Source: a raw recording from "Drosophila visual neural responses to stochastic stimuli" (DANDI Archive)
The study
The authors image motion-detection neurons in the optic lobe of living fruit flies viewing visual stimuli, and manipulate single cell types to ask how the timing of excitatory and inhibitory inputs bears on the speed tuning of motion detection. T4 (light edges) and T5 (dark edges) are direction-selective; T4 receives excitation from Mi1 and Tm3 and inhibition from Mi4 and CT1.

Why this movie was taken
It is one recording of many across manipulated and control genotypes, not chosen for what it shows. This female expresses tetanus toxin in Mi4 to block its synaptic output. T4 and T5 carry GCaMP6f, brighter as calcium rises (two-photon, 930 nm). Left: fluorescence, fixed contrast. Right: dF/F against each pixel's 25th percentile in the clip, -51.1% (black) to +637.1% (white), dim pixels damped. The clip is raw frames 1-780 of 12762, 4 averaged per frame, 195 frames, 0-59.69 s assuming 13 Hz (the series header says 3 Hz, taken to be an error). Stimulus content and times in the clip are not stored; scale not recorded. Frames appear already motion-corrected; 42 raw frames shifted over 8 px were moved back, so black margins and jumps can occur. Horizontal stripes or uniform flicker are probably stray stimulus light. The picture may be rotated or mirrored.

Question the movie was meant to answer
With Mi4 output blocked, does T4 and T5 calcium change during the session, and if so where and when?

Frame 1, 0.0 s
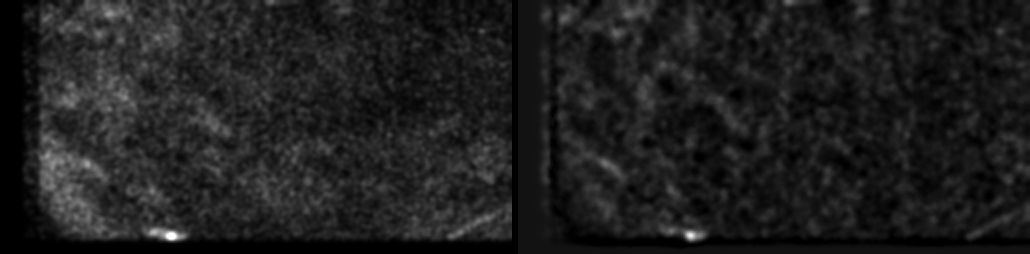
T4 and T5 are the fly's first strongly direction-selective neurons. In published anatomy, T4 dendrites lie in medulla layer 10 and T5 dendrites in the first lobula layer, and both send axons to four lobula plate layers, each tuned to one direction of motion. T4 compares neighbouring points in space: Mi1 and Tm3 excite it, while GABAergic Mi4 and CT1 are thought to inhibit the side of the dendrite that motion in the preferred direction reaches last. Here tetanus toxin cleaves synaptobrevin in Mi4, so Mi4 should still respond to light but release little transmitter. T4 loses one inhibitory arm and keeps CT1. T5 is not known to receive major Mi4 input, but it carries the same GCaMP6f, so the two types cannot be told apart by signal alone.

At the start most of this neuropil is quiet: GCaMP6f is dim and grainy, somewhat stronger toward one side, and dF/F is near baseline almost everywhere. The stronger resting signal probably reflects denser labelled processes or better focus, and a thin oblique streak may be a neurite. One compact spot at the tissue's imaged edge is bright and also raised in dF/F, so its calcium may be high, although motion at that border could do the same.

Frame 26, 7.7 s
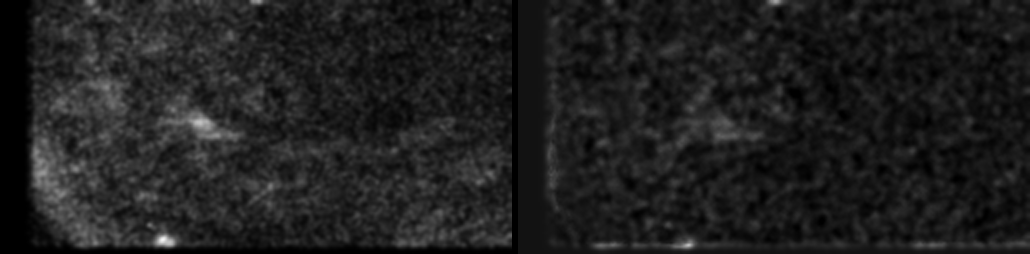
A small group of T4 or T5 processes in the interior raised its calcium repeatedly while most of the neuropil stayed quiet. One elongated patch is faint at first, brightens within the first second, is strongest from 2.8 to 3.7 s, nearly fades at 5.2 s, partly recovers at 6.2 to 6.8 s and is still raised at 7.7 s. GCaMP6f usually decays within about a second, so a signal of several seconds with a second rise suggests sustained or repeated input rather than one brief transient. Such confinement would fit retinotopic wiring, where a local stimulus drives few columns, but spontaneous activity is possible too. A second patch, nearer the edge of the imaged field, flares at 4.6 to 4.9 s and is gone by 5.8 s, just as the first dims.

Focus may contribute: the oblique neurite fades after 3.7 s, so the imaged plane probably shifted. The strips along the margins mark the edge of the recorded field as it shifts, not calcium. The edge spot stays bright but its dF/F wavers with that margin, which favours motion there. Nothing yet ties these events to lost Mi4 inhibition.

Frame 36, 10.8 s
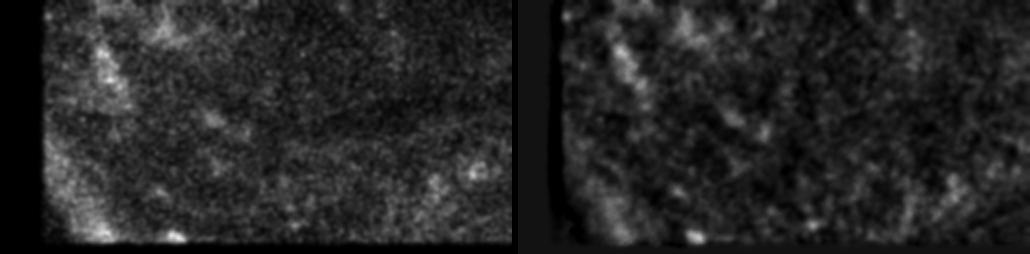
Small groups of T4 or T5 processes are now active at several separate sites, each with its own time course. The interior patch brightens again from 8.3 to 10.2 s, dipping at 8.9 s, which favours repeated input over one slow decay. A second group, between it and the nearest edge of the imaged field, rises by 8.6 s. Across the neuropil, a third builds by 9.8 s, peaks as a compact spot at 10.2 s and has faded by 10.8 s, a decay fast enough for a brief GCaMP6f transient.

Because these sites rise at different times, a shared rise in stimulus light cannot explain them. Retinotopic columns driven by different parts of a changing stimulus probably do: in three of five other flies viewed for comparison, one a genetic control, activity also starts at about 8 to 9 s, so the stimulus schedule is probably shared.

By 10.8 s the interior patch has dimmed while an elongated one, faint at 10.2 s, stands out nearer the field's edge. The tissue also shifted then, so a change of focal plane may contribute to both, and to the brighter corner band. Activity starting at this time in a control means that it does not require lost Mi4 inhibition.

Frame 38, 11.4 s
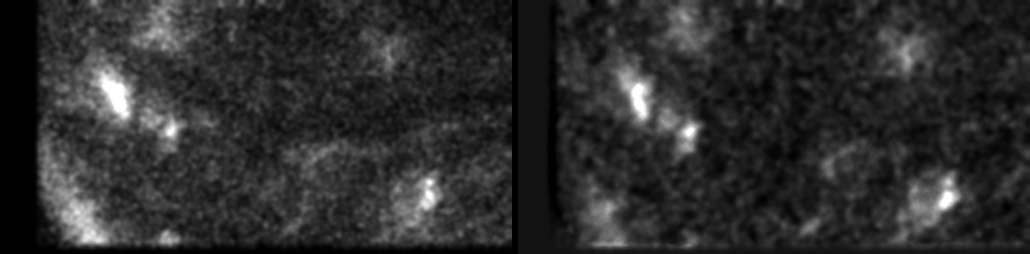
T4 or T5 processes near the edge of the imaged field now produce the strongest calcium rise so far. The elongated patch that was faint at 10.8 s surges by 11.1 s, a rise within about 0.3 s that fits GCaMP6f following a burst of synaptic excitation. The brain moves little over that step, so the focal shift suggested earlier is unlikely to explain most of the surge.

By 11.4 s the active stretch has shortened but stays intense, and a compact neighbour farther into the neuropil has switched on. A group across the neuropil strengthens over both steps, and a more diffuse one appears at 11.1 s and grows. The earlier interior patch is nearly gone.

Neighbours activating in sequence could reflect an edge crossing adjacent columns, but two sites cannot establish that, and the tissue shifts again by 11.4 s, so focus may contribute to the newest spot. Less inhibition from Mi4 could enlarge such responses in T4, but these may be T5 or normal in size.

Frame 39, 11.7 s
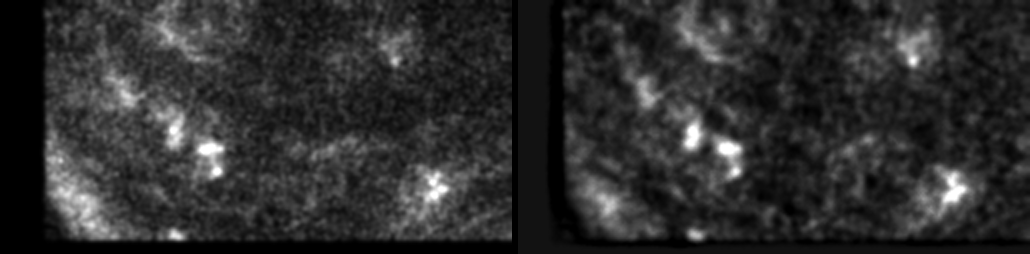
T4 or T5 calcium activity is now advancing from the edge of the imaged field into the neuropil, which strengthens the earlier suggestion of neighbours firing in sequence. The elongated patch at the edge collapses to a weak remnant, its neighbour brightens, and a third group farther along the same line, not evident at 11.4 s, switches on as two linked spots. The tissue shifts only slightly, far less than the spacing between these sites, and the dim remnant stays behind, so this is not one bright patch sliding across.

Such a relay is what retinotopic wiring would give if an edge crossed adjacent columns' receptive fields, each responding briefly. In a genetic control fly, activity starts to sweep across the neuropil at nearly the same time, 11.4 s, which makes a shared visual stimulus much likelier than spontaneous spread. The first patch's drop is quick for GCaMP6f, so a focus change may add to it, although the two active groups across the neuropil persist. One pass cannot show direction tuning, and its presence in a control argues that the relay itself needs no loss of Mi4.

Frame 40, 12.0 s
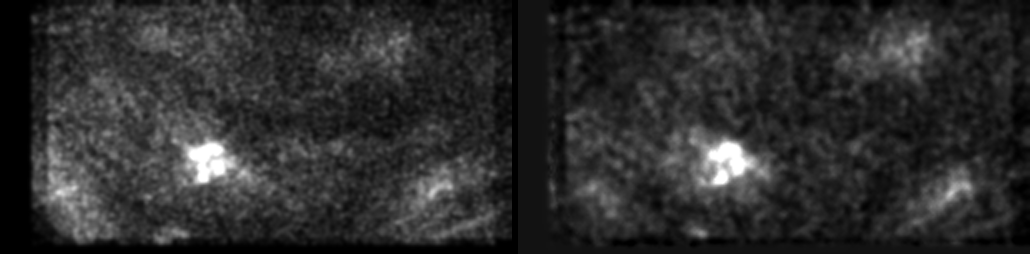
T4 or T5 calcium is now concentrated in the third group of the relay, which grows stronger in place rather than handing on to a fourth site. Its upper spot holds position and widens while bright lobes appear beside and below it, forming one compact cluster, probably several neighbouring dendrites or terminals driven together. dF/F there reaches the display limit, so the true peak may be higher. The middle group, intense at 11.7 s, is reduced to faint haze and the edge remnant is gone.

This order, with earlier sites off as the next peaks, fits an edge passing across adjacent columns, and the matching timing in a control fly makes a stimulus the likelier cause. The brain moved in this interval: new oblique streaks appear across the neuropil and the two active groups there become weaker and more diffuse, so a focus change may exaggerate both the losses and the new lobes. The large response would fit weakened inhibition in T4, but one genetic control reaches similar peak dF/F within its own clip, so the size alone is not evidence for it.

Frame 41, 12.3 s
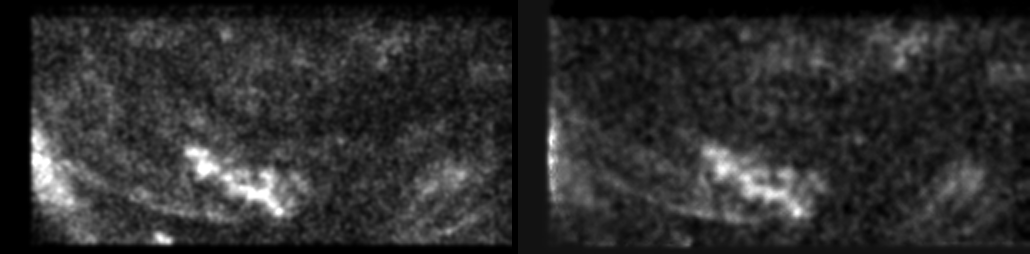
T4 or T5 calcium is now spread along a beaded, branching band instead of packed into one cluster. The band starts near the cluster's former position and reaches away from the bright corner band, into neuropil that was almost quiet at 12.0 s. The cluster's saturated lobes are gone and dF/F is lower, so calcium has apparently dropped there while more processes along the strip are active. An edge reaching further columns could do this, as could a plane that now cuts lengthwise through processes already active.

The brain clearly moved: a long curved neurite appears and the corner band brightens sharply. Loss of the cluster's peak within 0.3 s is also fast for GCaMP6f, so part of the reshaping is probably a change of plane. Smearing alone is unlikely, because the band has distinct beads and a side branch and the border spot stays compact. Measured from the border spot, the near end keeps the cluster's place while the far end extends the line already traced by the earlier sites, which supports a continuing relay. It carries no evidence for a Mi4 effect.

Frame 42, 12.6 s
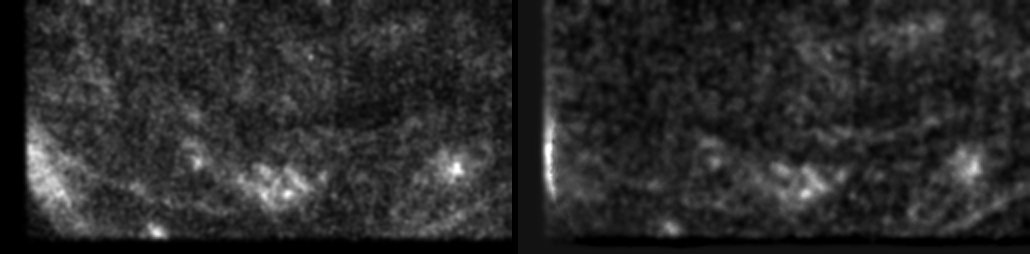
T4 or T5 calcium has probably dropped along most of the beaded band, leaving activity concentrated at its far end, away from the corner band. The two spots at its near end survive only as dim remnants, shifted by about as much as the border spot, so they seem to be the same processes at lower calcium. The bright spine between them and the far end is mostly gone. At the far end, a side lobe persists, a neighbour that was faint at 12.3 s is now clearer, and a compact spot stands out.

That order adds modest support for a relay across columns, since a uniform loss of focus should not dim one end and brighten the other. A tilted plane could, however, and the long curved neurite fades while a thin streak appears deeper in. Across the neuropil, a diffuse group tightens into a bright spot, perhaps a separate local response or processes coming into focus. Nothing here isolates an effect of silencing Mi4.

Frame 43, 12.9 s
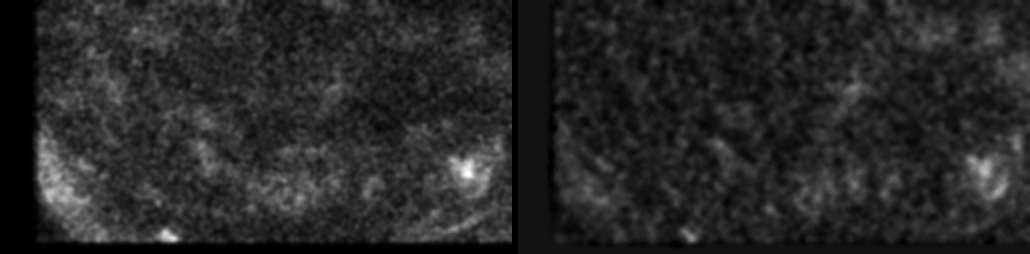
T4 or T5 calcium has probably fallen at the far end of the band, while the group across the neuropil stays active and recruits more processes. The band's compact spot and neighbours collapse to diffuse haze, with only a faint spot farther along, so the relay apparently loses strength here rather than passing a strong response onward. The group's bright core moves with the border spot, so it is the same site. Processes around it brighten into a partial ring, with dF/F raised along the arc and weaker patches beyond, perhaps neighbouring columns or arbors of the same cells.

These opposite changes argue against a shared change in stimulus light. The whole brain shifted again, however, and a tilted focal plane could blur one group while bringing the other's branches into view. The persistent core supports real local activity, as the last note considered, but whether a stimulus drives it, or Mi4 loss prolongs it, remains open.

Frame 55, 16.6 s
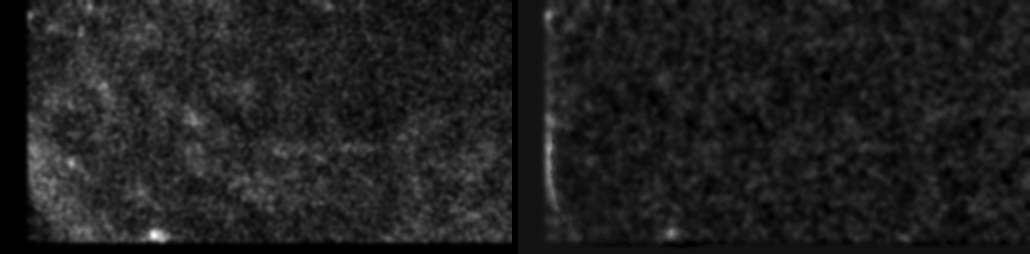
T4 and T5 have returned to a quiet state after the burst of local activity. The group across the neuropil loses its bright core by 13.5 s, leaving diffuse haze, then a faint remnant at 14.2 s that is barely distinguishable by 14.8 s. The streak beside it, probably a neurite, is still visible at 13.5 s, so focus alone is unlikely to explain the loss; calcium probably fell there, at a rate GCaMP6f can follow. From 15.4 to 16.6 s, interior dF/F is near baseline almost everywhere and no new group replaces the earlier ones.

Faint oblique patches near the corner band at 14.2 s appear as the tissue shifts and fade as it moves back, so they probably reflect displacement of resting fluorescence, as does the strip at the field's edge.

Losing Mi4 output therefore does not keep these neurons active after the burst here. Two genetic control flies fall nearly quiet over the same seconds, apart from brief local activity in one, so the simplest reading is that the moving edge had passed and excitation ended. In one of them, a uniform background glow stays high then, probably stray light from a bright screen, so a steadily bright scene apparently drives these cells little.

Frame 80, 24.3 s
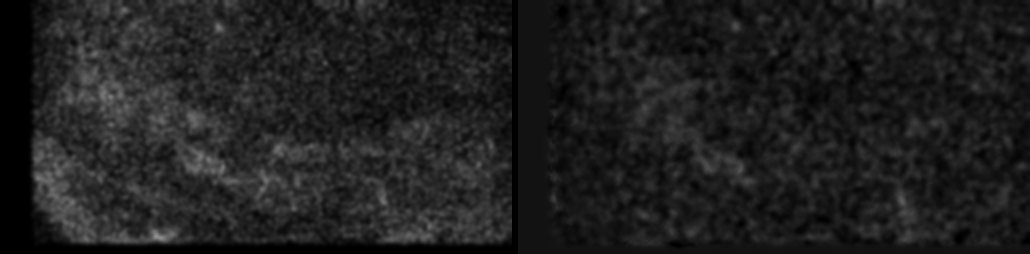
T4 and T5 stay quiet until about 23.1 s, then produce a weak wave of activity. Until then interior dF/F is near baseline, and the isolated specks at 20.3 s are too brief to count as responses. At 23.4 s an elongated process near the edge of the imaged field brightens, at the place that surged first at 11.1 s. It peaks at 23.7 s, with fluorescence about three times its level at 23.1 s, and has dropped by half at 24.0 s as faint activity appears deeper in. By 24.3 s a diffuse rise has moved farther along the same line, into the interior.

The order repeats the earlier relay, so an edge crossing the same columns in the same direction is the likeliest cause. In a control fly, activity also starts to sweep at about 24 s, while the stray-light background there falls, so this is probably a dark edge. That would favour T5, but the signal alone cannot show it. Brain movement at 23.4 to 23.7 s may distort the shape, yet a plane change would not be expected to light successive sites in this order.

The lull argues against continuous overactivity after Mi4 silencing. The wave is far weaker than the one near 12 s, which would fit T4 dominating that burst or a different focal plane.

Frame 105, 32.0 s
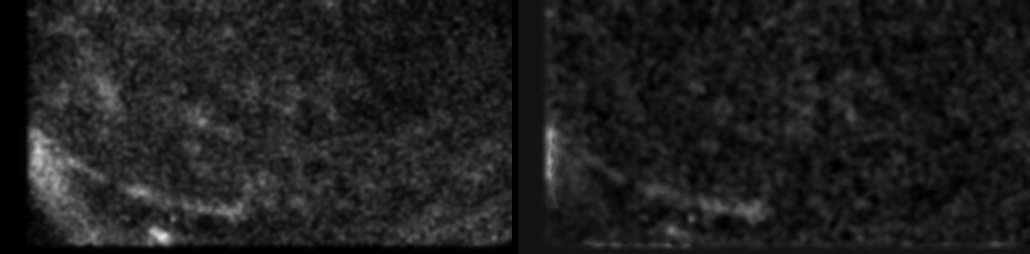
T4 or T5 calcium completes its weak wave and then returns to quiet. The diffuse rise at 24.3 s is followed at 24.6 s by two compact spots farther along the same line, which are dimmer at 24.9 s and gone by 25.2 s. That continued order makes weak, edge-driven calcium entry likelier than a change of plane. Other oblique processes then appear across the neuropil, fade gradually and are nearly lost by 29.5 s, probably a neurite or layer border drifting out of focus. The strip at the field's edge tracks displacement, not calcium.

No group resembling the earlier bursts follows. By 32.0 s, a long curved process extends from the corner band, with dF/F modestly raised, most at its far end. The band brightens too, as when a curved neurite appeared at 12.3 s, so a similar depth has probably returned, although calcium in the process could contribute. No beaded interior band accompanies it this time; if the depth is indeed similar, that favours real activity in the earlier band.

Two genetic controls are also largely quiet from about 27 to 32 s, when stray light is lowest and the screen was probably dark. Quiet here therefore needs no special effect of Mi4.

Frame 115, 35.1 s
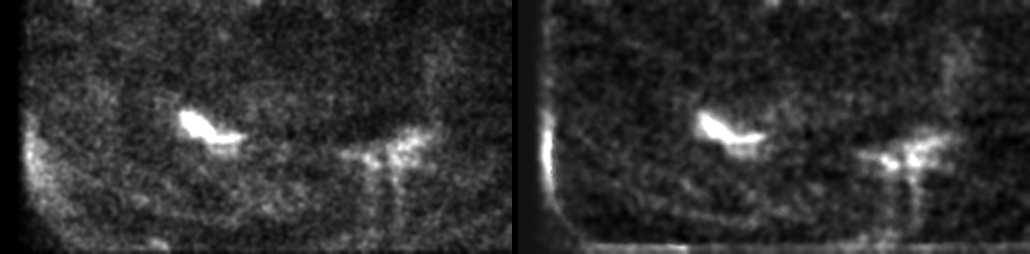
T4 or T5 calcium activity has returned at two separate places, ending a lull of about 10 s since the weak wave near 24 s. Across the neuropil, a diffuse group first rises at 34.5 s while the curved process and border spot hold position, so a change of plane is unlikely to explain its onset. It is strongest at 34.8 s, and by 35.1 s it is a bright branched cluster with two thin, parallel processes running toward the field's edge, probably neurites of the active cells. An interior patch, absent at 34.5 s, also reaches the display limit, too strong a rise to be resting fluorescence alone.

The curved process stays visible from 32.0 to 34.5 s, with an upturned far limb, then nearly disappears as the corner band shifts. It is probably resting signal at one depth, and the tissue movement may sharpen the new branches.

The far group leads the interior patch by about 0.6 s, so an edge may be crossing the columns from the far side. All five other flies viewed also respond between 33 and 36 s, two genetic controls included, so this burst is almost certainly evoked and does not itself show a Mi4 effect.

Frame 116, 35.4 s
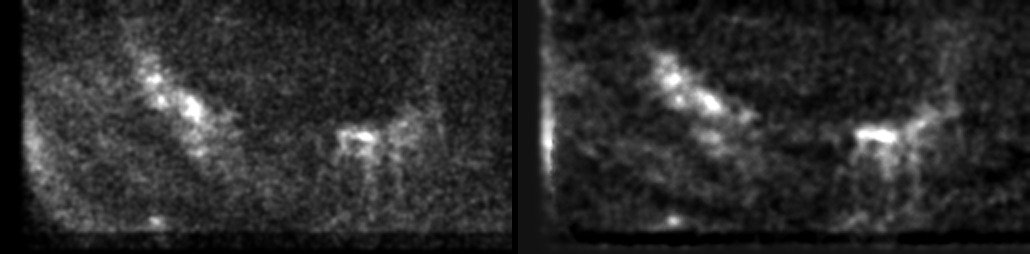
T4 or T5 calcium activity now involves more processes at both sites, and at each the active zone is moving toward the corner band's side. The saturated interior patch gives way to an oblique row of beads. Allowing for the tissue's displacement, judged from the border spot, the middle bead and a faint one beside it roughly match the old patch and its tail. The beads toward the corner band's side are newly bright, as is a weaker group on the opposite flank. They are probably neighbouring dendrites or terminals, perhaps in adjacent columns.

Across the neuropil, activity shifts the same way within the branched cluster: the limb nearer the interior patch brightens while the outer limb dims to haze. The parallel neurites persist beneath it, so the same cells are probably still in view.

An edge crossing columns in the direction opposite to the relay near 12 s would do this. Two genetic controls also reverse: activity sweeps one way near 24 s and the other way at 33 to 35 s. The brain moved substantially and a new plane could expose already active processes, but a shared direction at two distant sites is hard to get that way. None of this isolates a Mi4 effect.

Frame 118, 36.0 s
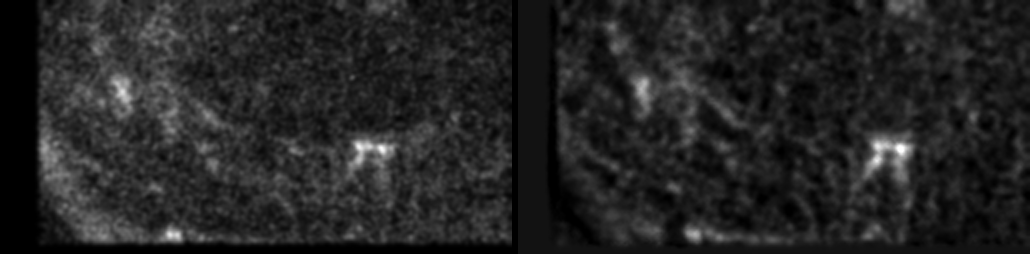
T4 or T5 calcium is falling in the interior while the group across the neuropil remains active, and the leading activity has moved on toward the corner band's side. Most interior beads dim by 35.7 s, the middle one most, while the border spot barely moves, so a lateral shift cannot explain the loss and a calcium decline is likely. By 36.0 s, the middle bead's expected position holds only a thin oblique streak, probably part of a neurite. A compact patch nearer the corner band is now the brightest interior site. It lies opposite to the direction the tissue shifted, so it is probably a different process, newly active as the next step of the wave that began across the neuropil.

The other group's inner limb stays near the display limit at 35.7 s, then resolves into two spots with legs reaching toward the field's edge. It moves with the border spot, so it is the same site, active for over 1 s through sustained or repeated input. Its outer limb has nearly gone.

This passage from far side to corner side runs opposite to the relay near 12 s and fits an edge returning across the same columns. In one genetic control, a matching sweep is over by 35.7 s, so the site that persists here is of interest, but timing also depends on where each fly was imaged.

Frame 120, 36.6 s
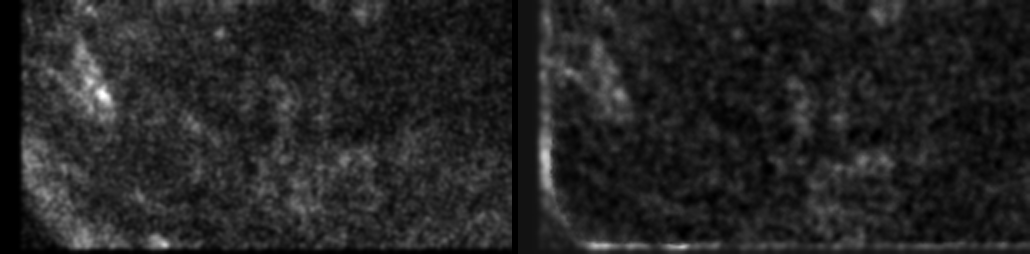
T4 or T5 calcium is probably falling in the group across the neuropil, while processes nearer the corner band remain active. The group's two bright spots and legs become a diffuse wedge by 36.3 s, then faint haze by 36.6 s, keeping their place relative to the border spot. The decline is slow enough for GCaMP6f, but abrupt loss of the legs and broad new haze suggest the focal plane also changed.

The interior patch follows the border spot's shift fairly closely, so it is probably the same site as at 36.0 s, and it lies where the surge of 11.1 s began. Its fluorescence broadens, then resolves into an oblique process with a bright bead and a fainter limb toward the field's edge, perhaps a branching arbor. dF/F drops while fluorescence stays high, partly because moving tissue is compared with different pixels' baselines, so a further calcium rise is not established.

The wave therefore ends at the site where the earlier relay started, which is what the same columns would give under an edge moving the opposite way. The sites' differing persistence still fits local drive; a Mi4 effect cannot be isolated.

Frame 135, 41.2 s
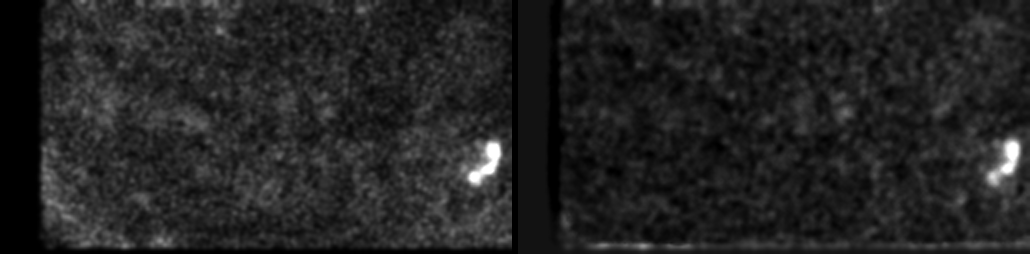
T4 or T5 processes on the far side of the neuropil, away from the corner band, build to one of the strongest calcium responses so far. Three faint beads at 38.8 s brighten by 39.7 s and approach the display limit as a curved, beaded process by 41.2 s. The arrangement is preserved, so these are probably the same dendrites or terminals. GCaMP6f rises much faster than this climb of over 2 s, so excitation was probably sustained or repeated. The bead nearest the interior lags the other two, which could mean neighbouring columns were driven in turn or calcium spread along one arbor. Tissue movement hides part of the site at 40.6 s, and focus may add some gain.

The patch near the corner band is gone by 37.5 s. Two weak mid-neuropil groups, already faint at 36.6 s, strengthen modestly by 37.5 to 38.2 s, then fade by 41.2 s.

Activity thus remains local and changes site. Lost Mi4 inhibition could permit a large T4 response, but T5 or normal drive could also produce this.

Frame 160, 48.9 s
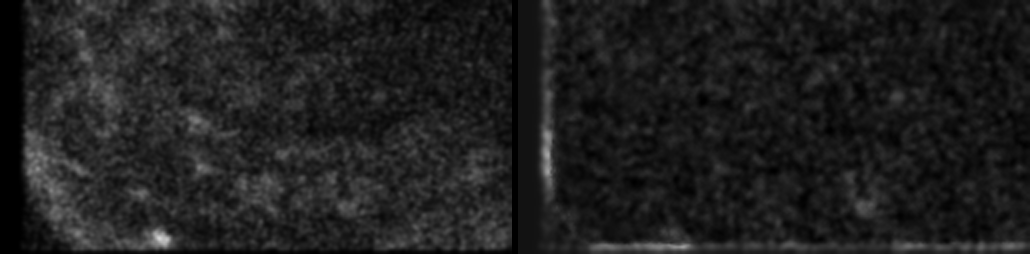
The strong T4 or T5 response on the far side of the neuropil ends, and these neurons return to near quiet. The curved process is still bright at 42.5 s, a weak curved remnant at 43.7 s, and not detectable by 44.9 s. The remnant keeps the process's shape, so at least part of the loss is probably falling calcium rather than lost focus. Counting its earlier climb, the site was raised for roughly 5 s, far longer than one GCaMP6f transient, so excitation was probably sustained or repeated. Its apparent second limb at 42.5 s is probably the same process averaged at two brain positions, not a newly recruited branch; this also lowers its apparent peak.

A mid-neuropil group rises weakly at 43.7 s, peaks at 44.3 s and is gone by 44.6 s. Near the same place a short process flashes at 48.0 s, and a faint patch follows elsewhere by 48.9 s. All five other flies respond between about 45 and 49 s, so these may be weak responses to the same stimulus.

Activity still switches off without Mi4 output. From 38 to 44 s, however, the two other Mi4-silenced flies viewed also hold local activity, while two genetic controls and a fly with altered Mi1 show none. That would fit prolonged responses after losing Mi4, but the fields differ and six flies cannot establish it.

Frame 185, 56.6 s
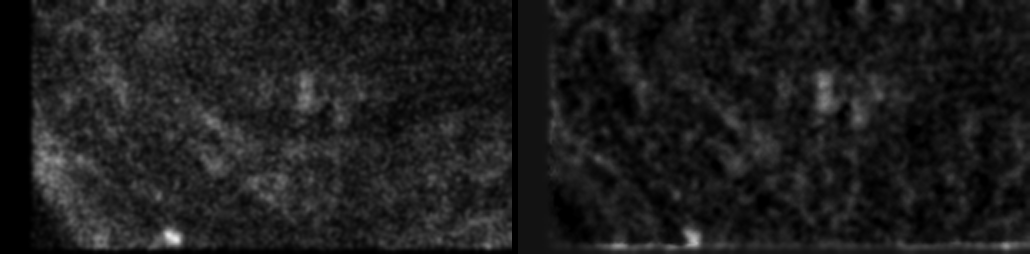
A small interior group of T4 or T5 processes is probably becoming active again after a mostly quiet stretch. The group is only a hint at 54.2 s, a diffuse patch at 55.4 s, and two elongated spots with a fainter neighbour at 56.6 s. It follows the border spot as the brain moves. The tissue sits in nearly the same place at 54.2 and 56.6 s, with similar oblique texture nearer the corner band, so displacement is unlikely to explain the gain, though a small depth change could sharpen it. The oblique texture itself is probably resting fluorescence set against shifted baselines.

The weak patch at 48.9 s persists for about 2 s, so it was probably a small response. A diffuse far-side patch lasts from 49.8 to 51.1 s. Below it, a compact process near the far-side one active around 41 s brightens from 50.8 s, peaks at 52.3 s and is gone by 52.9 s. Each lasts longer than 1 s, so these are probably small calcium responses rather than noise.

Activity remains sparse and modest without Mi4 output. The new group again changes location, and its drive cannot be read from this interval alone.

